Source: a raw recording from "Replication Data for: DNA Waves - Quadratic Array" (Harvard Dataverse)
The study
Cell-free polymer biophysics. Purified, fluorescently stained DNA solutions are pushed by pressure through a microfluidic channel holding a square array of fixed micropillars. DNA length (1 to about 166 kbp), concentration, buffer and pressure vary between recordings. Nothing is alive or enzymatically active.

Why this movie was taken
It is one of a pressure series (500 to 3000 mbar) with phage lambda DNA (48.5 kbp), 50 ng/uL in 0.1x TE; here nominally 1000 mbar. Nobody chose it for what it shows, and it may be uneventful. Single-channel widefield fluorescence, 10x, mid-array (inferred from file name). Grey is DNA-bound dye (YOYO-1 per the paper); brightness roughly follows local DNA amount and illumination. Pillars (pitch about 18 um) and walls are dark; they are not cells. About 1.60 um/pixel (inferred). 225 consecutive raw frames, 21.0 ms apart, 19 ms exposure, 42.77 to 47.49 s of a 90 s recording. Contrast is fixed for this movie (gamma 0.8) and not comparable with others. Pressure on/off times and flow direction along the channel are not recorded; fluid can pass several pillars between frames; single molecules are not resolved.

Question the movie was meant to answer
How is DNA fluorescence distributed across the array at this pressure, and does that distribution change over time?

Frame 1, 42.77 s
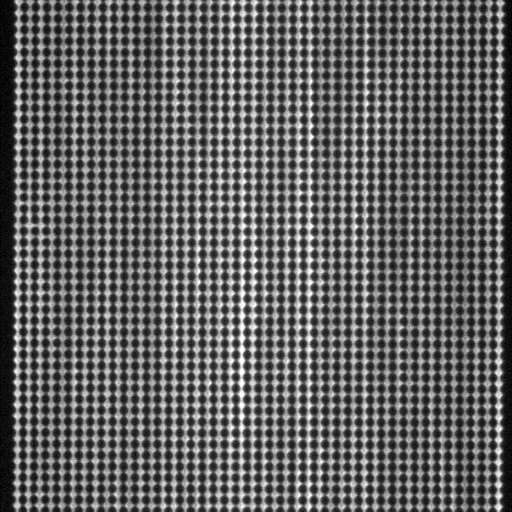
The system is a crowded solution of purified lambda DNA driven by pressure through fixed pillars. Each 48.5 kbp molecule is a flexible coil, roughly a micrometre in radius at rest and, from its base-pair length, some 16 µm or more if fully extended, close to one pillar pitch. In work on the same DNA in saltier 5x TE, 400 µg/mL was about four times the overlap concentration (PMC10893274), so 50 ng/µL would be about half of it; the low-salt buffer here should swell the coils and probably brings them close to touching. In other work, flow through such gaps stretches DNA faster than it can relax; the stored elastic stress can then destabilise the flow and redistribute the polymer into concentrated and depleted zones. The recording asks whether that happens at nominally 1000 mbar.

DNA already fills the pore space from wall to wall, but unevenly. It is enriched in narrow lanes parallel to the side walls, strongest in two near the midline, where signal continues through successive gaps between pillars. One lane is brightest only over part of its length, and dimmer, apparently DNA-poorer bands lie on either side of the central region. Such lane-width steps are too sharp for uneven illumination alone, although stretching or DNA stuck to pillars could contribute. The lanes probably follow the flow axis, but one frame cannot show whether they are moving, steady or immobile.

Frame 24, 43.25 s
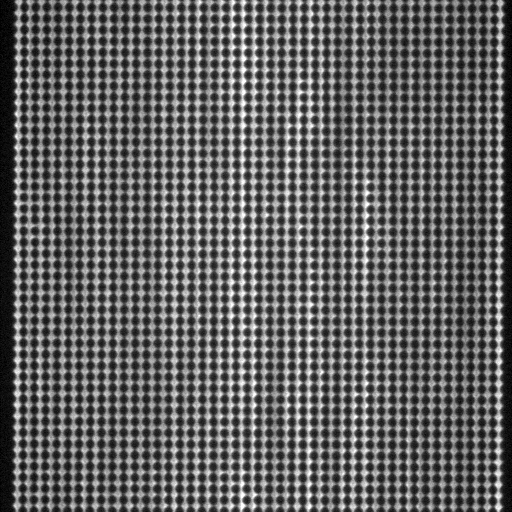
The DNA solution streams along the lanes in one direction, so they are moving fluid rather than DNA stuck to pillars. Between every pair of consecutive 21 ms views the pattern of rich and poor stretches reappears about 8 to 9 pillars farther along, always toward the same end of the array, which means roughly 7 mm/s. The strong stretch in one midline lane has been carried out, and DNA is now enriched farther along much the same track. The second midline lane has broken up and become more diffuse, while a new enriched segment about seven pillars long has appeared in a flanking lane. The central region stays richer in DNA than its flanks.

Fluid moves about eight pillars during the 19 ms exposure, so a small DNA-rich patch would be smeared into a streak that long; segment length alone does not prove that many molecules act together. Probably, stretched DNA stores elastic stress that made the flow unsteady and moved polymer between lanes, here or upstream. Concentration differences carried in from upstream could look the same. The persistent central bias may partly reflect illumination.

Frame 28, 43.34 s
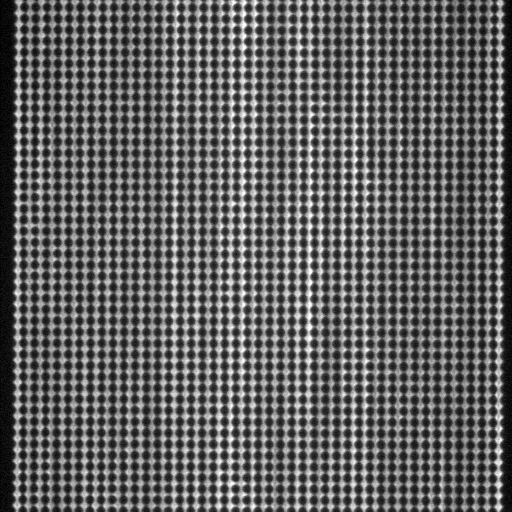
The DNA solution keeps delivering rich and poor stretches along the same lanes, with no net trend. The flanking segment has lost its strong local enrichment, while the second midline lane, diffuse before, now carries a DNA-rich stretch along roughly 20 pillars. The first midline lane is less continuous than before. The pattern looks different from one 21 ms view to the next mainly because it moves: each view matches the previous one displaced by about 7 to 9 pillars along the array, and the second lane's rich stretch arrives from the upstream end in this way. The same few central tracks are repeatedly occupied.

Such rapid turnover therefore fits DNA-rich and DNA-poor fluid being swept through the array. Stretched polymer may still exchange sideways between lanes as it travels, but most of the change at any one place is transport. Recurring tracks may reflect a structured supply from upstream.

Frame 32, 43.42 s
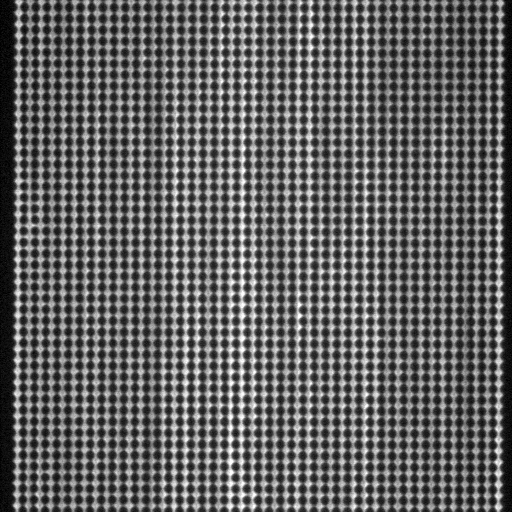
The solution carries DNA-rich and DNA-poor packets along the channel and out of view. The enriched stretch of the second midline lane shifts toward the same end of the array in successive 21 ms steps of about nine pillars, then is gone. A thin DNA-poor band beside it travels about 29 pillars in three steps before leaving, so rich and poor fluid move together. This is the direction in which the whole pattern shifts at each step.

The pattern thus moves at about 7.5 mm/s, passing some 400 pillars per second, about 2.4 ms from one to the next and probably too fast for lambda coils to relax in between. Exposure blur alone would span about eight pillars, so it may account for much of the streak length. The paired rich and poor bands fit polymer shifted sideways between lanes, here or upstream. The first midline lane is now the more continuous one, with no overall trend.

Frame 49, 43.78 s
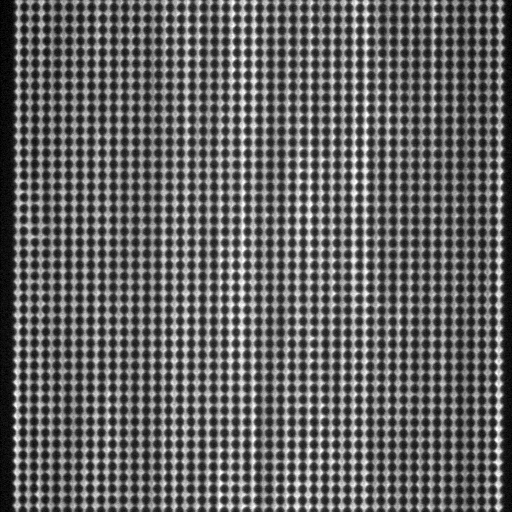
The DNA solution briefly hands its richest stream to another track while the contents of all tracks are swept through. The first midline lane, about a third richer than the average gap at 43.42 s, falls to about 15 to 20% above it from 43.53 s, with its DNA spread toward the next gap. A lane between the second midline lane and the side wall gains meanwhile and is the single richest gap for much of 43.6 to 43.74 s, when it reaches its strongest state, about 25% above average. By 43.76 s the first midline lane has recovered beside it.

The pattern still shifts about 8 pillars per 21 ms the same way, so fluid crosses the view in roughly 0.11 s and was replaced about three times; these tracks outlast any one packet. That suggests a sustained upstream supply, or a flow pattern that keeps gathering polymer in the same places. The first midline enrichment sits one gap over at different points along the array, which fits sideways polymer shifts driven by elastic stress but does not prove them. The enriched tracks lie roughly five to six pillars apart, and the overall central bias is unchanged.

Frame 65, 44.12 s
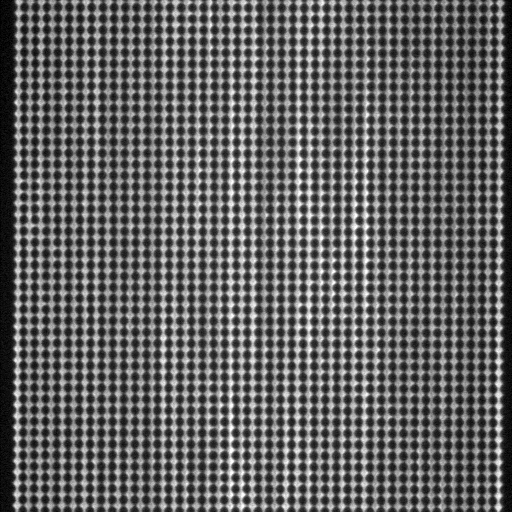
The flowing DNA keeps to the same few enriched tracks while their relative strength changes over tens of milliseconds. The outer track, strong at 43.78 s, stays about 20 to 24% above the average gap until about 44.0 s and then weakens. The second midline lane strengthens over the same period, from about 14 to 23% above average by 43.95 s, so it nearly matches the first midline lane and all three are rich together. At 44.06 s the second lane's DNA is spread over neighbouring gaps, displaced up to two pillars sideways. The first midline lane is patchy then, and from about 44.08 to 44.12 s it is strongest about one gap closer to the nearer side wall. A relatively DNA-poor band persists between the midline lanes.

This wandering argues against DNA caught on particular pillars. It fits polymer-rich streams nudged sideways, probably by elastic stress, because a coil spends only about 2.4 ms between pillars. Lambda relaxes far more slowly, in 1.43 s by a measurement used for a more concentrated solution (PMC10893274), and probably in about 0.1 s when dilute. Meandering upstream would look the same. The wandering also makes the five-to-six-pillar spacing approximate, so I would treat it as weak evidence for a preferred spacing. No net trend is visible.

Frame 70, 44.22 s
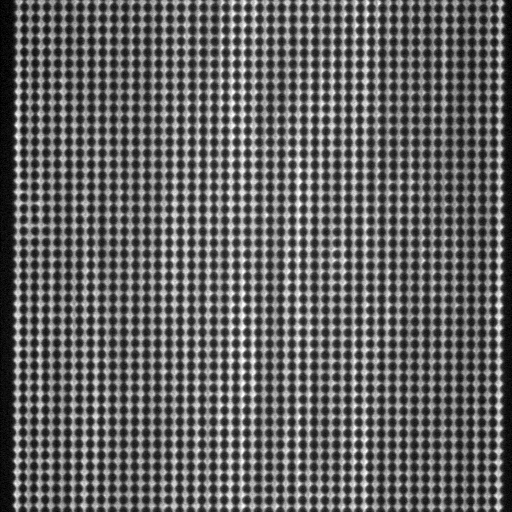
The DNA solution is still being reshuffled along its usual tracks, with no net build-up or loss. The first midline track stays DNA-rich, but by 44.18 s its polymer spreads into the next gap toward the second midline track, and at 44.22 s the stream occupies two to three neighbouring gaps and steps sideways along its length. The second track remains partly enriched but weakens after 44.18 s. The outer track fluctuates and ends rich mainly at one end of the view. Sideways steps suit elastic stress pushing polymer across lanes, although streams could arrive already bent.

Transport along the array continues throughout: each 21 ms view matches the last displaced by 8 to 9 pillars in the established direction, about 7.5 mm/s. The view holds about 46 pillar rows, or 0.82 mm, so a packet crosses it in about 0.11 s and is seen in only five or six frames. It also deforms on the way, which makes single packets hard to follow by eye even though the pattern as a whole moves steadily.

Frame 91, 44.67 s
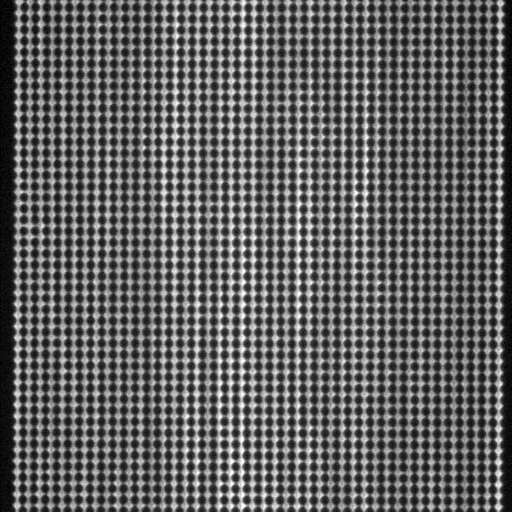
The DNA solution keeps exchanging polymer among its usual tracks as it flows, and one more track now carries a clear enriched stretch. At 44.29 and 44.37 s the first midline track is rich along much of its length. By 44.52 s the second carries a long rich stretch, which at 44.58 s spans two neighbouring gaps, then weakens. At 44.67 s the outer track is enriched locally, and DNA is also concentrated on the opposite side of the first midline track, six to seven pillars away, stepping one gap sideways along its length.

The added track lies at a distance like that between the others, but neighbouring tracks do not rise and fall together, so a spacing selected by elastic instability is not shown; a patterned upstream supply could also set it. In contrast, a small patch near one side wall shows signal bridging the cross-gaps at the same pillars in every view, about half as bright again as typical cross-gaps there. The site is therefore fixed, probably DNA caught there or a locally altered gap, although its pillars look regularly placed. Overall, DNA shows no net accumulation or loss.

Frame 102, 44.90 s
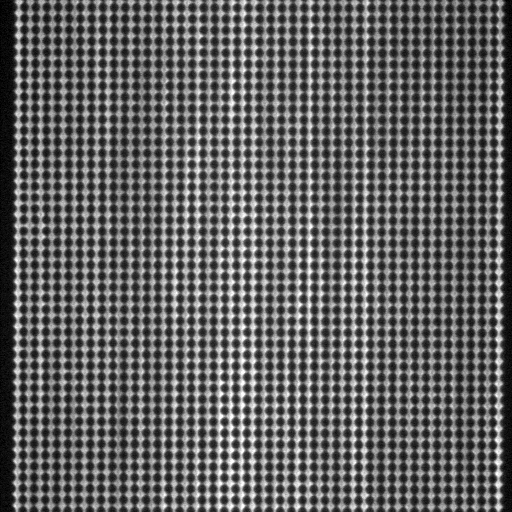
The DNA solution is still redistributing along the same tracks, with no net build-up. The first midline track stays occupied throughout and broadens, so that by 44.90 s its polymer fills two to four neighbouring gaps over much of its length. The outer track is enriched over shifting stretches, is weak at 44.81 s, then recovers along much of the array. The second track also comes and goes, and now straddles two gaps. Fluctuations this quick suggest the supply to each track varies while its approximate position persists.

On the opposite side, the local enrichment seen at 44.67 s is gone; DNA there now lies mostly two to three gaps closer to the midline and steps sideways along its length. Elastic stress could be deflecting one stream, or a different one may have arrived. Either way, my six-to-seven-pillar distance was momentary, further weakening the case for a selected spacing. The small bridged patch near the side wall persists, consistent with trapped DNA or a partly blocked gap.

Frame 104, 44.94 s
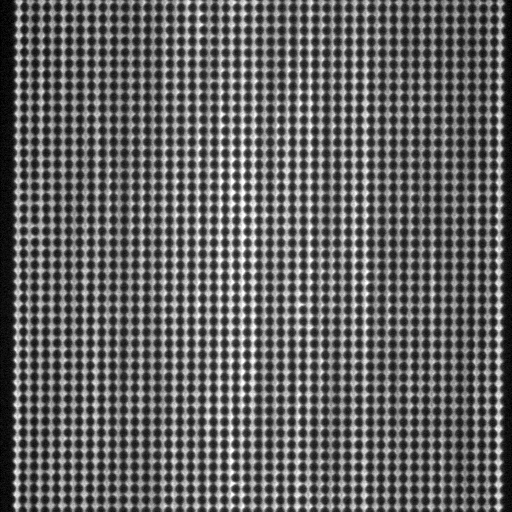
The DNA solution sweeps a broad, rich stretch of the first midline track along the array within two 21 ms steps, with no net gain or loss. This stretch, two to three gaps wide, lies near the upstream end at 44.90 s and moves about ten pillars per step, past the middle of the view, by 44.94 s. The second midline track starts as a narrow stream confined to one gap over more than a third of the view. At 44.92 s its enrichment is concentrated in a shorter stretch, and by 44.94 s it is weaker and shared with the neighbouring gap at one end. The outer track keeps shifting enriched stretches.

Diffusion cannot do this. In other work a lambda coil diffuses at roughly 0.5 µm²/s, so it would cover only about 0.2 µm in 42 ms and need minutes to cross one pillar pitch. Flow carries the polymer, mainly lengthwise as the moving stretch shows; the smaller sideways changes could be made here, probably under elastic stress, or arrive as a differently shaped stream. The bridged patch near the side wall stays put while the lanes change.

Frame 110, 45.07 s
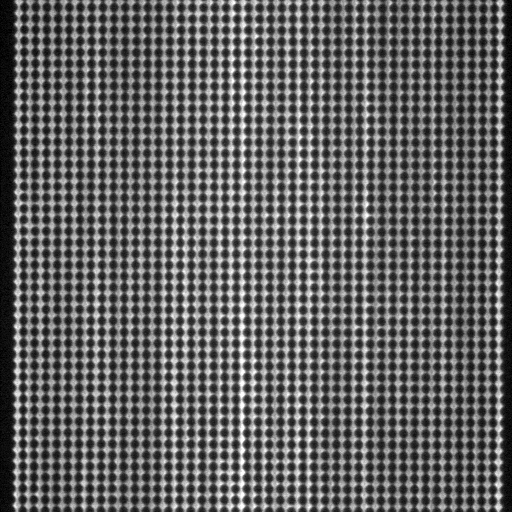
The DNA solution replaces its broad rich stream with a narrow one arriving from upstream. The polymer that filled two to four gaps of the first midline track at 44.94 and 44.96 s continues along the array at roughly eight pillars per step and is at the downstream edge by 44.98 s. Behind it a narrow stream enters, confined mostly to one gap, and by 45.00 s occupies the upstream half of the view. That gap stays occupied through 45.07 s, when it is about 35% richer than the average gap, although the enriched stretches along it change and its middle is now weaker. The second track also persists, stepping one gap sideways along its length, while the outer track stays patchy. There is no clear net gain or loss.

The narrowing is therefore mostly one packet leaving and a differently shaped one arriving, not a stream being squeezed in place between these pillars. The whole pattern shifts 8 to 9 pillars per 21 ms, about 7 mm/s. Elastic stress may have gathered the narrow stream upstream. Repeated narrowing and broadening so far looks like fluctuation, not progressive lane formation.

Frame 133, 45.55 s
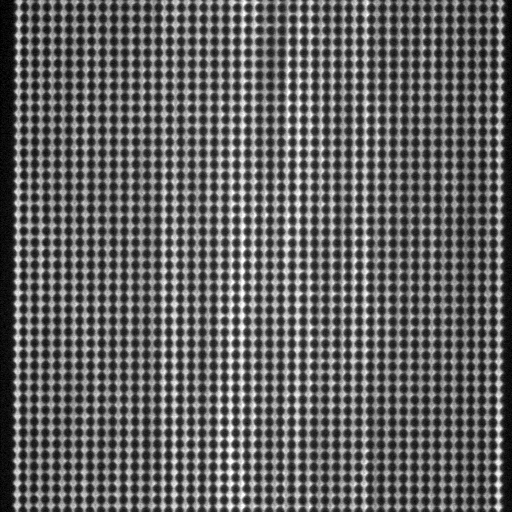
The DNA solution keeps its richest stream on the first midline track, but the confinement to a single gap did not last, so that narrowing was a fluctuation rather than progressive lane formation. By 45.30 s the stream again fills two neighbouring gaps over part of its length, and at 45.55 s it steps sideways by about one gap along the array. The second track and the outer track are enriched over changing stretches; the outer one becomes prominent at 45.47 s.

By 45.55 s a short DNA-poor band lies between the midline tracks at one end of the view, directly beside a rich stretch of the second track displaced one or two gaps toward the midline. This pairing fits polymer shifted from one gap into its neighbours, probably by elastic stress, but adjacent rich and poor streams arriving from upstream would look the same. From frame to frame the pattern still moves about 8 pillars per 21 ms in the same direction, so the fluid was replaced four to five times while the tracks stayed, and there is no clear net gain or loss.

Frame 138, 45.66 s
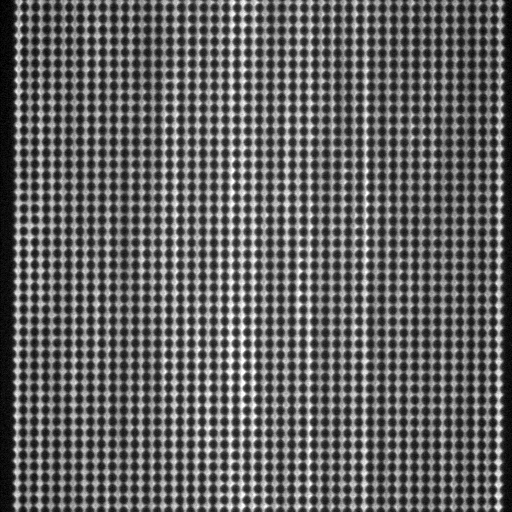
The DNA solution gives clear packets of polymer carried through the array in one direction. A rich stretch of the first midline track, one to two gaps wide, moves toward the end where the DNA-poor band lay at 45.55 s, by about 6 to 10 pillars per 21 ms through 45.61 s. That band is gone by 45.57 s, consistent with being swept out. At 45.64 and 45.66 s, a broader stretch behind it and an enriched segment of the outer track shift the same way.

The whole pattern moves 8 to 9 pillars per step, the same direction and about the same 7 mm/s as before, although a travelling pattern could move differently from the fluid. Packets leave within about 0.11 s, so each remains visible for only a few frames. Meanwhile, the second track's one-gap sideways steps still fit elastic stress or meandering from upstream, and overall DNA shows no clear gain or loss.

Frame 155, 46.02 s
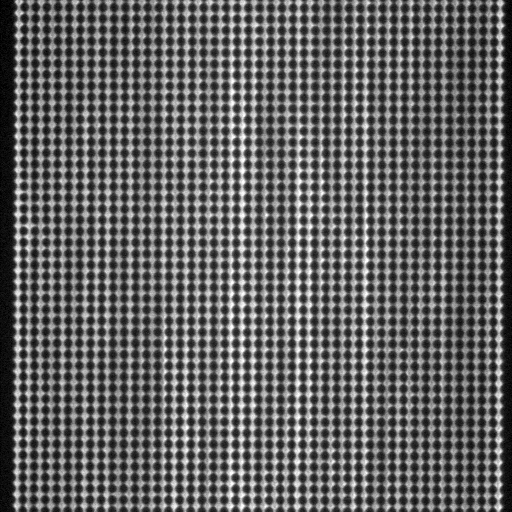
The DNA solution keeps its set of tracks while polymer passes through them, and by 46.02 s the two midline tracks and the outer track are all enriched at once. The first midline track narrows from about three gaps to mostly one by 45.72 s, weakens in its middle at 45.78 s, then broadens and narrows again. The outer track strengthens at 45.78 s. The second sharpens into a long stream by 45.95 s and then spreads into neighbouring gaps toward the outer track, with a short DNA-poor band on its other side.

The pattern keeps moving the same way at about 9 pillars per 21 ms, or 7.5 mm/s, so the fluid in view was replaced about three times and the tracks again outlast their contents. The three now lie five to six pillars apart. Elastic stress could select such a spacing, but a patterned upstream supply would hold the tracks in place equally well, and recurrence at the same gaps does not separate them. There is no clear net gain or loss.

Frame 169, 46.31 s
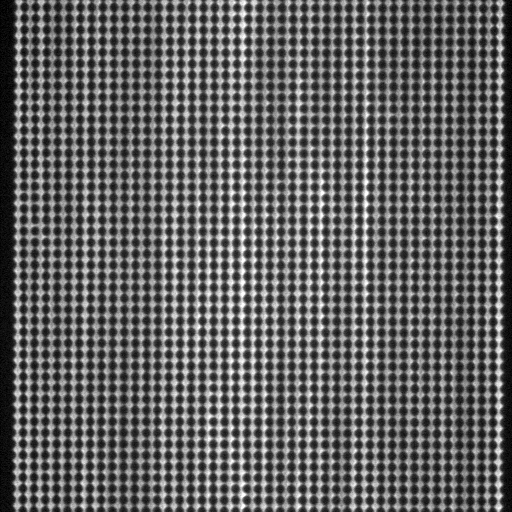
The DNA solution keeps feeding the same three tracks, and a narrow, very rich stretch of the first midline track is swept through the view. The second midline track carries a strong stretch two gaps wide at 46.06 s, and all three tracks are enriched together again at 46.16 s. At 46.23 s polymer concentrated mainly in one gap of the first track lies near the upstream end; it passes the middle at 46.25 to 46.27 s and reaches the downstream edge by 46.31 s, about 35 pillars in 84 ms, or 7 to 8 mm/s. At 46.31 s the outer track has a long rich stretch, while part of the second stream lies two gaps closer to it, about four pillars away instead of six.

That sideways step shows the roughly six-pillar spacing is only approximate along a single stream. Elastic stress could be pushing the polymer across gaps, or a bent stream may have arrived from upstream. Fluid was replaced about two to three times, so the track positions again outlast their contents. The bridged patch near the side wall remains, and there is no clear net gain or loss.

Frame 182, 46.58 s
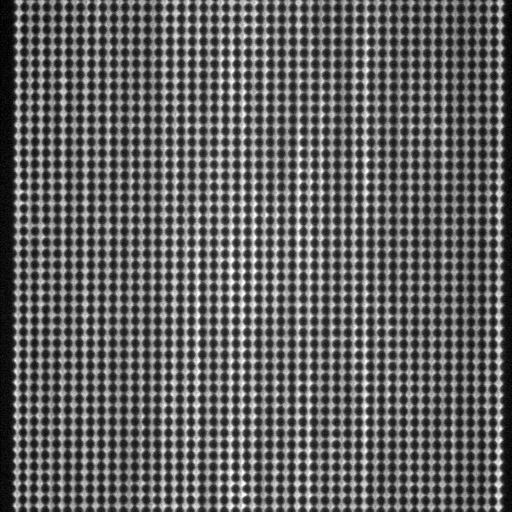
The DNA solution is still shifting polymer among its established tracks, with no clear net gain or loss. The first midline stream broadens over two to three gaps by 46.39 s and stays broad in places. By 46.58 s its richest path alternates among neighbouring gaps along the array. The second track is rich over a long stretch at 46.50 s, then over shorter ones, while the outer track ends enriched along much of its length. A weaker stretch also appears about four gaps from the first track, on its opposite side.

The pattern continues in the established direction at about 8 pillars per 21 ms, close to 7 mm/s, so fluid in view was replaced two to three times and the tracks again outlast their contents. The stream's splitting and stepping between gaps fits stretched DNA deflecting its own flow, but a bent or braided stream from upstream would look the same. The four-gap neighbour, against five to six between the other tracks, argues further against a single selected spacing.

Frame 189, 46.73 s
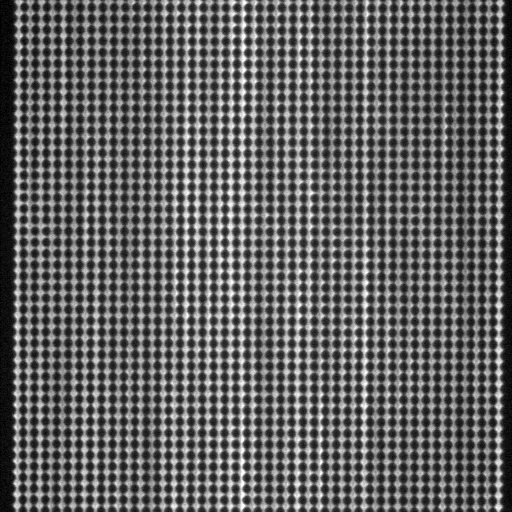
The DNA solution briefly focuses its polymer onto the three established tracks, then spreads it again, with no clear net gain or loss. The first midline stream, split among gaps at 46.58 s, concentrates mostly in one gap by 46.63 s. At 46.65 s the second and outer tracks are narrow and rich beside it, but by 46.69 s all three have weakened over much of their length. By 46.73 s the first stream is strong again at one end, steps one gap sideways through the middle and returns near the other end, while DNA is also enriched four to five gaps away on its far side.

The whole pattern advances 8 to 9 pillars per 21 ms throughout, about 7 mm/s in the same direction as before. The displaced middle section could therefore be a bend carried in with the fluid, or polymer deflected here by elastic stress.

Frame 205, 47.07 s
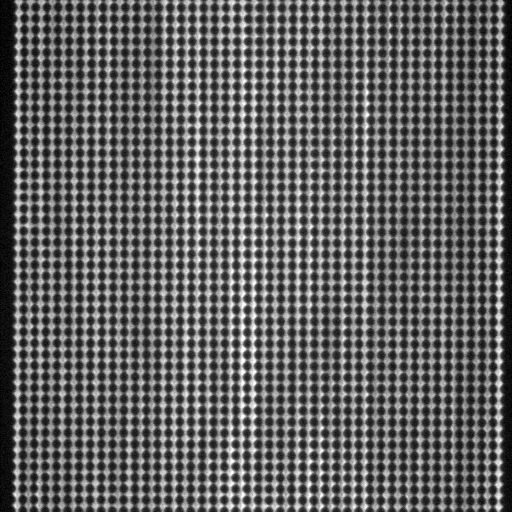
The DNA solution gathers polymer into both midline tracks, then loosens that arrangement, with no clear net gain or loss. From 46.79 s the first and second tracks are enriched together over long stretches, the first widening to two gaps in places. From about 46.90 to 46.98 s the first track is at its strongest, about 35% richer than the average gap, and the band between the two is distinctly DNA-poor up to 46.94 s. That pairing fits polymer drawn out of the gaps between the streams, here or upstream. The strong stretch then reaches the downstream end, and by 47.01 s the contrast has softened. At 47.07 s the second track is weak, while the first is richest in its upstream half, spilling one gap toward the second. The outer track keeps only a short stretch.

DNA is also enriched about four gaps away on the first track's far side at 47.01 and 47.07 s, so this neighbour recurs at a closer spacing than the other tracks. With about 9 pillars travelled per 21 ms, fluid was replaced about three times in all and about once during the strong state, so that state may have been little more than one long supply of rich fluid passing through. Elastic stress or a varying upstream supply could explain its rise and decay.

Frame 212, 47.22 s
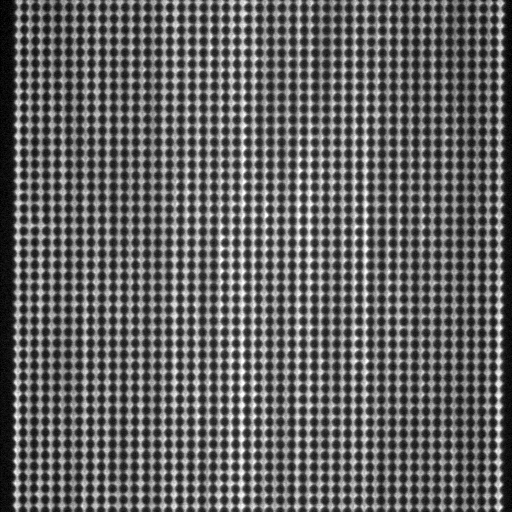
The DNA solution gives another clear sign of carrying polymer along the array. The rich stretch of the first midline track, one to two gaps wide, leaves the end where it was concentrated at 47.07 s and advances about eight pillars per 21 ms through 47.11 s. The second and outer tracks then take more of the DNA. Between 47.20 and 47.22 s, their rich stretches shift the same way by roughly seven or eight pillars. Similar shifts in three tracks make chance matches less likely and support about 6 to 7 mm/s, although a travelling pattern could still differ from the fluid's speed.

So the fast turnover of rich stretches is probably mostly transport through the view. Elastic stress could still create the streams, here or upstream, and by 47.22 s the three tracks again lie five to six pillars apart. Within the outer track, DNA still spreads into a neighbouring gap. There is no clear net gain or loss.

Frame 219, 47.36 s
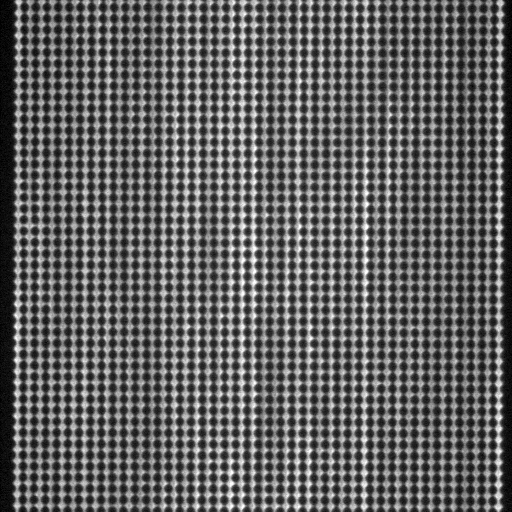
The DNA solution keeps carrying rich stretches along the array, and its streams bend as they go, with no clear net gain or loss. From 47.22 to 47.26 s the rich stretches of the second and outer tracks continue the same way, with the pattern advancing about eight to nine pillars per 21 ms, extending the earlier run.

By 47.32 s part of the first midline stream lies one gap closer to the second track, beside a short DNA-poor band. By 47.34 s both appear shifted along the array. A second displaced stretch follows and occupies the middle of the view by 47.36 s, while the second track has weakened and a faint extra strand lies two gaps outside the outer track.

Because the sideways displacement travels with the polymer, at least part of the bend was probably made upstream and carried in, rather than formed at these pillars. Elastic stress could have made it there, but the frames cannot exclude an uneven supply.

